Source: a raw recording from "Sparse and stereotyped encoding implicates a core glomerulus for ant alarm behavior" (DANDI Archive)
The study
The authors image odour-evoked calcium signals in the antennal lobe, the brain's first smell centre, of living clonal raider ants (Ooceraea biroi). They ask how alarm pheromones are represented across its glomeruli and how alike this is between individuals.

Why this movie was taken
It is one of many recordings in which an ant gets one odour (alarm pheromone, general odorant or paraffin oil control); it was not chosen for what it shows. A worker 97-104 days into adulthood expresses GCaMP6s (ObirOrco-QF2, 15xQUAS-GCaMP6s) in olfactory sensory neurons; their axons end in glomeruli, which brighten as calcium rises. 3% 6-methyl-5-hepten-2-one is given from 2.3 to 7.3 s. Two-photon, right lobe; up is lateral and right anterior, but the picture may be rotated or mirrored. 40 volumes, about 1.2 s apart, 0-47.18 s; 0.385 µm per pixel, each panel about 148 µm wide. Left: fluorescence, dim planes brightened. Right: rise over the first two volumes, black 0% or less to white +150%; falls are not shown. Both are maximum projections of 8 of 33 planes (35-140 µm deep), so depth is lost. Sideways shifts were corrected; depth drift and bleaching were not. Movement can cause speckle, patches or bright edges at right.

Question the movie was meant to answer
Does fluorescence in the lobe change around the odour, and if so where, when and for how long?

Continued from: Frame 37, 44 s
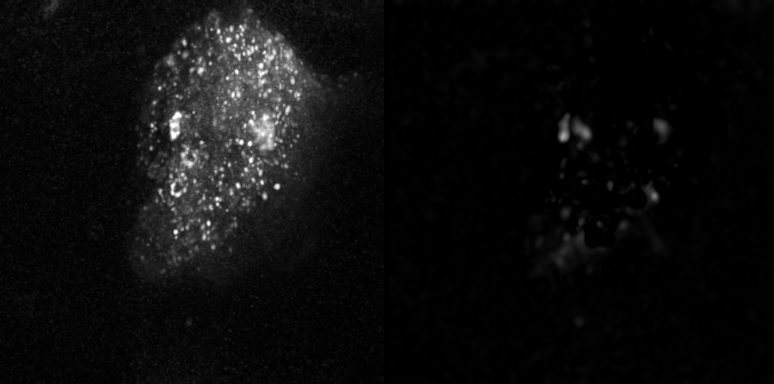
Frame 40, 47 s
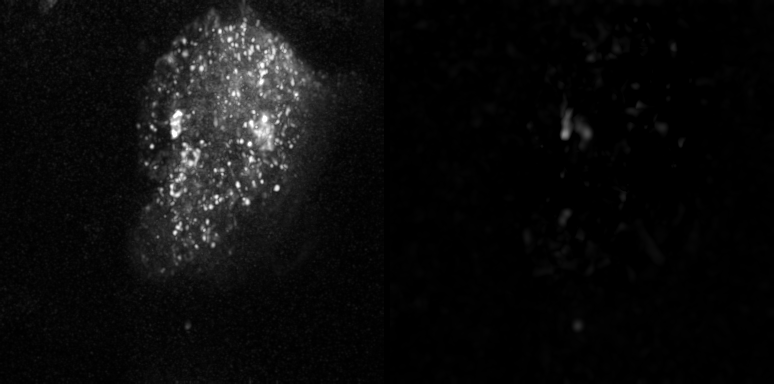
The recording ends about 40 s after the ketone stopped, with one glomerulus still slightly above rest and a second, unrelated-looking group of terminals at nearly its brightest. The return from the displaced position continues unevenly: by 45 s the compact marginal spot is gone as the band outside the lobe flashes back, at 46 s a thin curve outlines the narrow end, and by 47 s most rises have faded and the lobe resembles its resting state about as closely as it did at 8 s.

That near-return is a useful test. The terminal cluster's rise breaks into specks by 46 s and only weakly recovers, leaving its core about 15% above rest, as expected if a delayed calcium rise has mostly cleared. Its pairing with the faint spot outside the lobe breaks down, since that spot strengthens meanwhile. The elongated cluster under the tailed spot remains 50-55% above rest with its outline unchanged, so a lasting depth offset no longer explains it well; sustained calcium in its endings is likelier. The tail above the spot lengthens and shortens within two volumes, which probably is a shifted edge. Further weak or brief responses could be hidden by movement or lie in unshown planes.

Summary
Olfactory sensory axons carry odour signals from the antenna into the lobe's glomeruli. There, spiking lets calcium into the terminals and GCaMP6s brightens. At 0-1 s the terminals were at rest. At 2 s, as the ketone was switched on, rises scattered across the lobe with branching arcs and a crescent at its narrow end, as if the tissue had moved in depth. During the odour no glomerulus rose and held steadily; a rounded mid-lobe rise near 6-7 s was brief and changed shape.

At 11 s one terminal cluster near the margin began to brighten. It stayed 8-18% above rest to 17 s, reached about 45% from 19 to 25 s, and was still about 15% above rest at 47 s. Across the lobe an elongated cluster brightened slowly from about 28 s to 50-60% above rest and stayed there. Around both, the lobe kept returning to similar positions, notably at 17-18, 25, 27-30, 38 and 41-42 s. Edge crescents, a band outside the lobe and a marginal punctum came and went with it, so movement, perhaps from muscle or haemolymph pumping, explains most other rises.

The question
Fluorescence does change around the odour, and the movie gives a probable answer. The burst at 2-4 s is mostly displacement: its edge-following shapes and marginal punctum recur without odour at 17-18 and 41-42 s. The likely response is one glomerulus, roughly 10 by 12 µm, rising from about 11 s, strongest at 19-25 s and declining over the next 20 s. At matched positions of the surrounding tissue it is about 10-25% brighter than before 11 s. The delay fits this preparation: in the other recordings viewed, glomeruli first rise at about 6-13 s, and the laboratory measures peaks at about 10-16 s (PMC11265976). The same cluster rises in the same ant's other trial with this ketone. The link is not proven, because there is no paraffin oil trial, depth shifts modulate the signal, and spontaneous firing is possible. A large response across the shown planes is unlikely; small ones, decreases, or activity in the other 25 planes cannot be excluded.

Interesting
1. Two other ants given this ketone also brighten one glomerulus in a similar place, from about 8-12 s. It may be the same glomerulus, tuned to this ketone, or one that fires readily in any trial. I favour tuning, with moderate confidence. Interleaved oil trials, measured odour arrival and depth-registered volumes would test it.

2. The elongated cluster stays bright for about 20 s even when the lobe is nearly back at rest. Its axons may fire spontaneously for long periods, or respond very late. I favour spontaneous firing, with low confidence, because in the same ant's other trial it starts bright and dims. Long recordings without odour and silencing the antennal nerve would separate these.

3. Some terminals form rings several micrometres across, and in two other ants a ring brightens as a unit. Sensory axons may therefore occupy the rim of a glomerulus, leaving the core to other neurons, although single-axon loops are possible. Confidence is moderate. Synaptic and projection-neuron labels in fixed brains would help.

